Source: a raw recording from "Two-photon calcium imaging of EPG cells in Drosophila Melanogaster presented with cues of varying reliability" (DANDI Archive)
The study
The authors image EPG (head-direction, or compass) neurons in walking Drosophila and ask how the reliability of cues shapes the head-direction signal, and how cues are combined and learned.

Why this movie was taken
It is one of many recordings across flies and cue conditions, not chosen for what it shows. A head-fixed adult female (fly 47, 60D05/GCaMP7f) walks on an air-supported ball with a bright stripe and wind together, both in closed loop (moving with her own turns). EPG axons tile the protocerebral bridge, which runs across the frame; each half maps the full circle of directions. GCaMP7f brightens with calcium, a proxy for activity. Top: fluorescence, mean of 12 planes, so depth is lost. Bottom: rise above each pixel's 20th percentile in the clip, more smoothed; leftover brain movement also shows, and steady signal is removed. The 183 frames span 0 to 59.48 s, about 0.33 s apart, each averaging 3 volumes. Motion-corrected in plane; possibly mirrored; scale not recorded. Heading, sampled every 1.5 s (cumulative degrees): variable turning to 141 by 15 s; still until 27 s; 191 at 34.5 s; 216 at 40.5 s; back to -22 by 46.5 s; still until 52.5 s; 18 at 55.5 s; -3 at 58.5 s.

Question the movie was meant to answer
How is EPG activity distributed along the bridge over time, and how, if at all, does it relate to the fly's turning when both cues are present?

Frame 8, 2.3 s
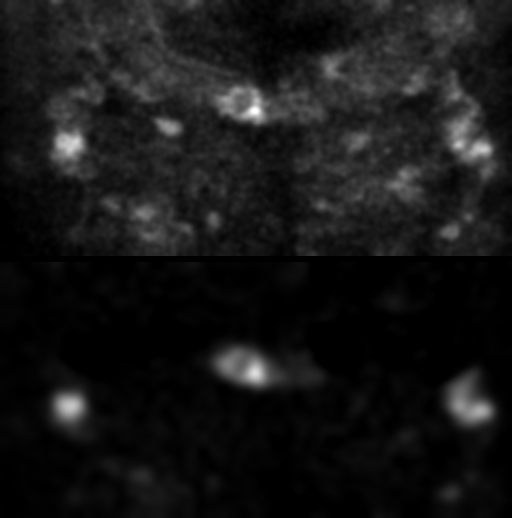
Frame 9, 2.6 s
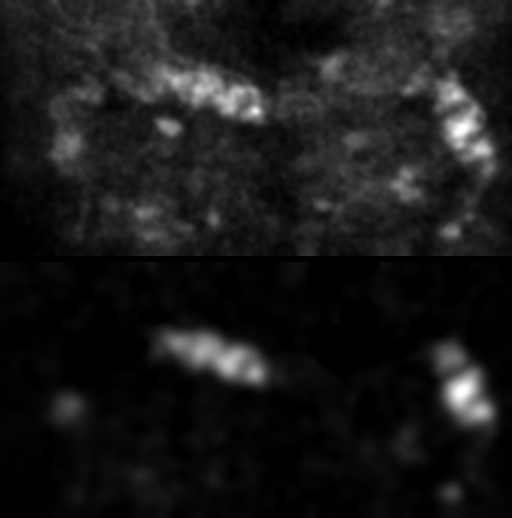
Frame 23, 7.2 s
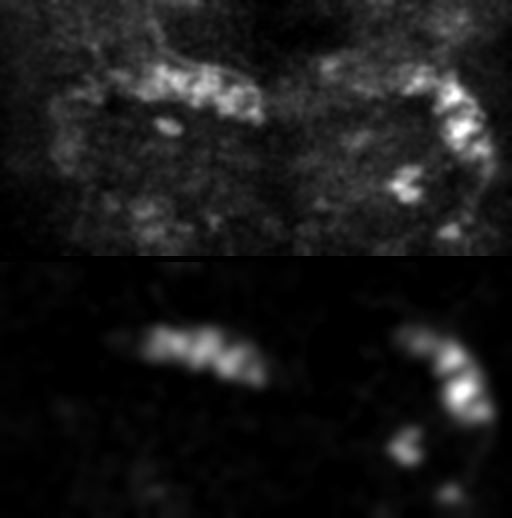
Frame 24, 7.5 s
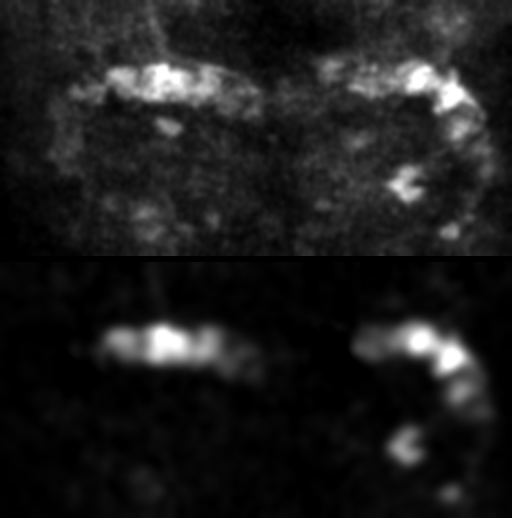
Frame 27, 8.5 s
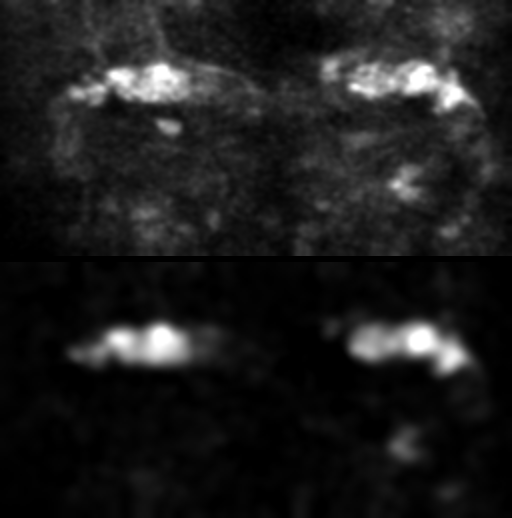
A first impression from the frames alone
Same bump place at different headings on the way out and back: hysteresis or a sticky stopping place. The pattern at 45.1 s closely resembles the hold at 3.3 to 7.2 s, yet heading was 83 to 97 degrees during that hold and 33 at 45.0 s. The bump then jumps within one frame at 45.4 s. It also jumps about one glomerulus in one frame at 2.6, 7.5 and 43.5 s. At about 31 to 37 degrees per second, a 50-degree mismatch implies more than 1 s of lag, more than the few tenths of a second estimated for the whole clip. Ring friction, preferred bump positions or competition between a stable cue anchor and self-motion could make the bump stick and then jump (inference). Coarse heading samples and calcium decay are the main alternatives.

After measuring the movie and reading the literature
Fly compass revisits one place; stickiness unproven
On the way out and back the fly's compass activity paused at the same place although the heading readings differed by about 50 degrees, but with one heading reading every 1.5 seconds an ordinary delay during a fast turn cannot be told apart from a compass that sticks.

What is not settled comes first. Whether the bump of activity sticks needs continuous heading, and the clip gives one reading per 1.5 s. Two available checks, stationary offsets and simulated delayed tracking, came out against a plain delay; one, matched headings, came out against sticking.

Seen, once in one fly: activity rests at the same place outward and on return, with profiles correlating 0.944 across holds against 0.95-0.98 within them. It moves there in fast steps, 4 of which reach 40-52 degrees in one frame. All 4 fall inside the only four heading intervals that change by 50 degrees or more, so the fly turned stepwise too. The first reader listed heading dwelling and jumping at the same moments as a refutation; at this sampling it is met only coarsely.

The 50-degree mismatch depends on the reading of 33 at 45.0 s, within a fall from 80 to -22. No outward reading lies near it. A 0.3 s delay puts it on a straight-line fit, but 0.6 s, best for the whole clip, overshoots by 31 degrees. The better matched pair, 80 and 83 degrees, still differs by 18-24 degrees in the sticky direction.

A trailing compass should differ by direction of approach. At 0.3 s delay, 7 of 8 overlapping pairs differ the other way, mean +9 degrees, where planted backlash gives -27 to -9. At 0.6 s the data mean is +1 and 4 of 8 pairs have the sticky sign. Conversely, simulated lag without backlash seldom reproduces the 44-45 s hold unless decay is slow, and matches all measures in 0 of 320 runs; 50 degrees of backlash matches in 1 of 320. Offsets in six stationary epochs fit 40-50 degrees of backlash better than a straight line (rms about 7 against 17), but an uneven map or slow offset change fits them too.

Averaging three volumes blurs 0.33 s, and the mean of planes hides depth; neither would create a shared resting place. Sparse heading sampling could create the whole mismatch. The clip was also chosen as the most-turning of three stretches.

Other movies do not decide: two have three pairs each, one has none, one tracks too weakly, and fly 32's 34 pairs have the sticky sign but poor tracking.

I favour stepwise turning, a short delay and ordinary offset variation, at about 55%. Lag, abrupt turns and tests for preferred positions are published (PMC5440168, PMC4205811, PMC11537979). The source passages read do not report this event.

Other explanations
1. Backlash or friction of about 40-50 deg, about 12%. FOR: six stationary epochs fit with rms 6.4-7.1 deg, against 17.2 without (six points, fitted gain, and backlash size chosen by scanning); 44-45 s position is within 15 deg in 22-45% of runs with 50 deg; the whole-clip misfit cannot exclude 50 deg. AGAINST: the planted matched-heading test at 0.3 s; only 1 of 320 runs with 50 deg backlash matched all four measures.
2. Slow offset change, or a fixed uneven map between heading and measured phase (unequal groups, brightness), without memory, about 25% as the main cause. FOR: stationary positions are nearly monotone in heading, steep below 141 and flat from 141 to 189; revisits near heading 0 agree within about 10 deg at lags 0 and 0.45 s (one at -7 deg differs by 19). AGAINST: does not by itself explain the moving 43.5 s difference.
3. Preferred stopping places, about 6%. FOR: few rest places, steps near one group. AGAINST: heading also rested at few values; intermediate bump positions occur at 31-32, 43-45 and 55 s. Dwell clustering was not tested statistically.
4. Splice, saturation or brain movement, 2% or less: no repeated frames, under 0.7% saturated pixels, both halves agree.

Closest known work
Nearest: PMC11537979 (opened by keyword). Tests in darkness whether EPG bumps settle at preferred positions or integrate unevenly, and its abstract reports a surprisingly continuous representation. Left as new: only whether the bump trails by direction with two reliable cues, which this clip does not establish.
PMC5440168 (opened by keyword): turn-signal latency and delay-driven bump error; same lag idea.
PMC9286743 (opened by keyword): model plateau under 30 deg/s and a cited impairment in flies for slow turns; here turns were fast.
PMC4205811 (opened): fast body turns in freely walking flies.
PMC12321575 (opened): source; tracking and offset.
Seelig and Jayaraman 2015: not found open, not read.

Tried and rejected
My first verdict (lag about 85%, interpretation not supported) was withdrawn after adding planted controls and removing a 20 s window that had excluded the one strongly sticky pair, 7.5 against 42.0 s (-36 deg at 0.3 s, -28 at 0.6 s). Whole-clip misfit as proof against hysteresis: too weak below 80 deg. Linearly interpolated heading: cannot show steps under 1.5 s. Same-fly stripe-only movie: phase too weak (mean vector 0.34). Simulated heading paths assume one turn per interval with random timing and gain 1.2; results depend on that.

